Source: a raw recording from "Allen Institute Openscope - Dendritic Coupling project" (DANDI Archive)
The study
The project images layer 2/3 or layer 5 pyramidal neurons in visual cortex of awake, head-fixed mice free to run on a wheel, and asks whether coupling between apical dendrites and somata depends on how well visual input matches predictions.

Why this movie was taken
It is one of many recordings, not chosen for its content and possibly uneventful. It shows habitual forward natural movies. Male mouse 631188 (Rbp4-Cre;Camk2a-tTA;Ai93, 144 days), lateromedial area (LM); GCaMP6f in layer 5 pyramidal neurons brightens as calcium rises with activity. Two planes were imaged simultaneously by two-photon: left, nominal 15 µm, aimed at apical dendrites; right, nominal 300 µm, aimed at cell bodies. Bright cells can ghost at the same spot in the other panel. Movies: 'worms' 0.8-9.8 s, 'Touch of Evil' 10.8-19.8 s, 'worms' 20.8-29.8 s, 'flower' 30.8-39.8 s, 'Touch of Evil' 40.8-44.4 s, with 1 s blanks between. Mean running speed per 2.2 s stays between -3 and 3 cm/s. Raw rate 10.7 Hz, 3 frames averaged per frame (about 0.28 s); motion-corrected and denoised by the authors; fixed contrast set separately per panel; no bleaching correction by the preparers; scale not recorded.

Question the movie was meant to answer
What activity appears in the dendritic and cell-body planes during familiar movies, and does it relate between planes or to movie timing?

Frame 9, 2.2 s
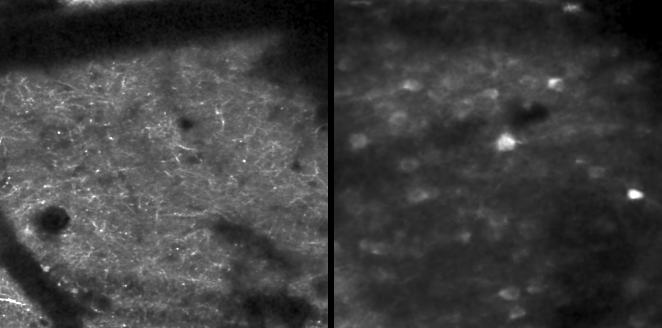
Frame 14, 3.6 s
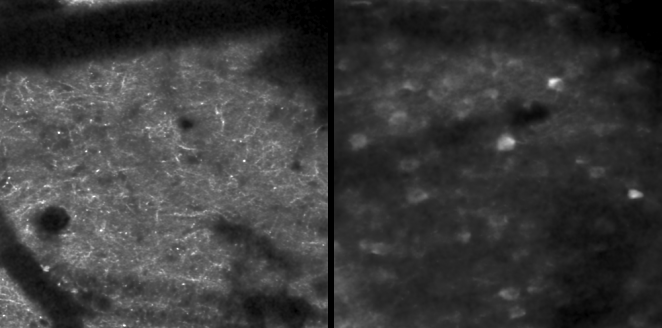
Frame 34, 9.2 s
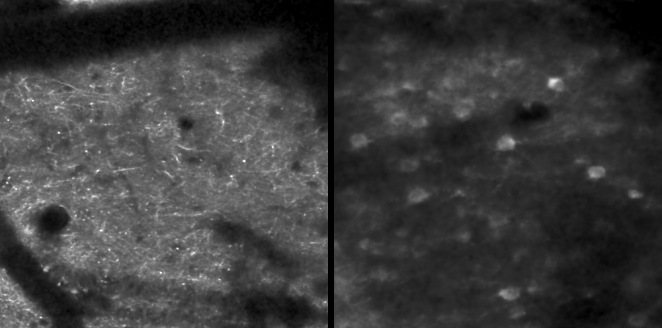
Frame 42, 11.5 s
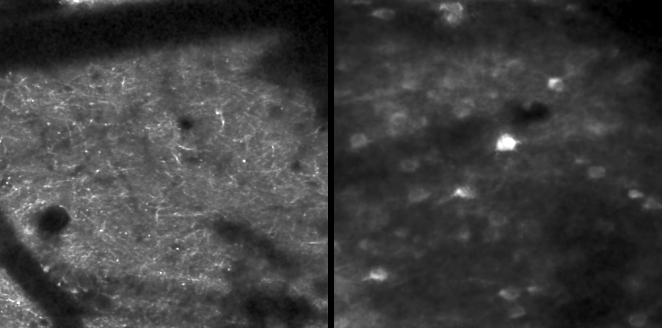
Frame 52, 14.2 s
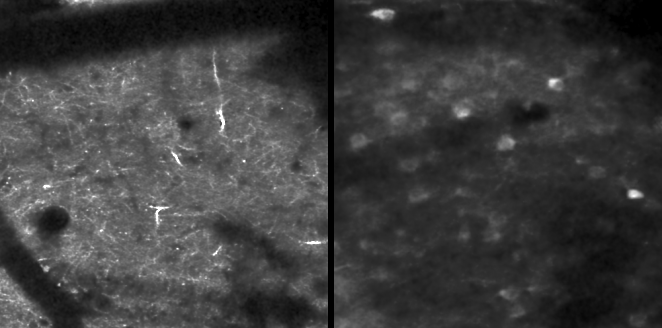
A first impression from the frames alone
Soma-tuft coupling fails only for the one somatic jump that begins in a blank. Seen: the dendrite brightened with the vessel-side soma at about 2.2, 11.5, 21.5, 32.4, 37.4, 39.7 and 41.6 s, and stayed dark at 20.1 s. New point: all seven coupled jumps began while a clip was on screen (39.7 s only just before 'flower' ended), whereas 20.1 s fell in the blank. The 20.1 s somatic signal was strong, so a weak burst is not an obvious explanation. Inference: tuft invasion or a tuft spike may need concurrent visual or feedback drive. Known from other work cited in the notes: many layer 5 somatic transients fade before the distal tuft (PMC6974354), so one failure could be chance. The pair's anatomical identity is also unproven.

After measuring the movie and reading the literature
One cell-body burst missed its outer branches
In one deep-layer neuron of a mouse's visual cortex, seven of eight strong calcium bursts in the cell body came with a signal in its presumed outermost branches; the one full miss began as the film gave way to a blank screen, but a single such event cannot show that the blank caused it.

The test that would settle this, many size-matched somatic events in blanks and in clips for a traced cell, could not be run. What follows is about one pair.

Layer 5 cells send a trunk to a tuft near the brain surface, and it matters when cell-body activity reaches it. In this movie the presumed tuft dendrite responded to 7 of 8 large events of one soma and not to the one at 20.1 s. Fitting the dendrite's own response pattern puts any hidden response there below about 15% of normal. The resting dendrite stays in view, motion is negligible and the soma's footprint is unchanged. Display clipping hides the soma's peak, but unsaturated rim pixels show the event was as large as others that were coupled. Averaging three raw frames and the authors' denoising blur timing and could hide a weak or brief tuft signal; they are unlikely to remove one of normal size, since the same processing kept the others. The 44 s excerpt holds just one large blank-onset event for this cell, and that limits everything.

Two points narrow the first reader's title. Coupling is graded: at 11.5 s, in a clip, a larger somatic event produced a third of the usual corner response and almost none in a second branch. And the soma began to rise within a frame of clip offset, while the tuft plane had been quiet for about five seconds and around the clip's only backward wheel movement. Blank, offset, quiet state and movement cannot be separated.

Across correlation-defined pairs in four natural-movie recordings, large events were missed in 1 of 2 blank or border cases and at most 1 of 33 clip cases; small ones were missed in 3 of 3 and 4 of 5. This goes partly against an ordinary reading, since a large miss is rare here, but one large event at the same border in another pair was coupled. Pooled tuft onsets look scarce in blanks only with one choice of lag. On another day the same soma's tuft could not be matched.

The nearest opened paper, PMC6974354, found that about 40% of layer 5 somatic transients in V1 fade before the distal tuft, mostly small ones, with no effect of visual stimulation versus darkness. What is left as new is a single large miss in LM at clip offset. Its cause is untested. I favour ordinary variable coupling (about 62%), then a quiet or movement-related state (about 20%); stimulus-gated recruitment stands at about 8-9%.

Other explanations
1. Tuft recruitment needs visual or feedback drive (about 9%). For: the only large miss began at offset; pooled tuft onsets were rarer in blanks than soma onsets with a 0.28 s lag (2/71 vs 37/297, Fisher p 0.017). Against: with no lag 6/71 vs 49/297, p 0.097; events not independent; coupled border event in rec_15983858.
2. Tuft-wide quiet or movement/arousal state (about 20%). For: the tuft panel was quiet from about 14.5 to 21 s, starting 5 s before the blank, and the 2.2 s bin at about 20-22 s has the clip's only backward wheel movement (-3 cm/s). Against: 21.5 s, in that bin, was strongly coupled.
3. Two cells that usually co-fire (about 7%). For: no trunk traced; branch amplitudes vary independently. Against: pairing r 0.79, beyond all shifts; this soma is the dendrite's best match.
4. Artefact (about 2%): saturation, z-shift, neighbour, crosstalk. Against: checks.

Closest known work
PMC6974354 (Francioni 2019; passages opened), the nearest: same phenomenon, layer 5 soma transients absent from the tuft, about 40%, mostly small; coupling unchanged by visual stimulation vs darkness or running (their Figure 5B caption indicates that it plots this). Differs: V1 not LM, gratings vs darkness not 1 s blanks between natural movies, individually followed cells, mostly GCaMP6s. Left as new: a single large LM event missing the tuft at clip offset, cause unknown.
PMC10860604 (Gillon 2024; passages opened): related OpenScope project, not same-cell; discusses context-dependent coupling.
PMC10192216 (search abstract only): earlier OpenScope apical dendrite and soma dataset.
PMC4358988 (abstract only): bursting and coincidence detection in V1 layer 5 cells.

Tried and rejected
Saturated soma mean as a size measure (clipped; replaced by rim). Same pair in rec_15983954 (ROIs not matched). Pooled onset counts in blanks: lag-dependent, not accepted. Automated detectors: apparent clip misses in main soma (129,213) at 33.2 s and probably rec_15985753 at 35.0 s are timing errors. Rec_15983858 'tuft' at (317,298) is on a bright cell in both panels, probably crosstalk; rec_15983545 blank events have no clear partner soma. The first draft misquoted soma saturation at 20.1 s; corrected here.

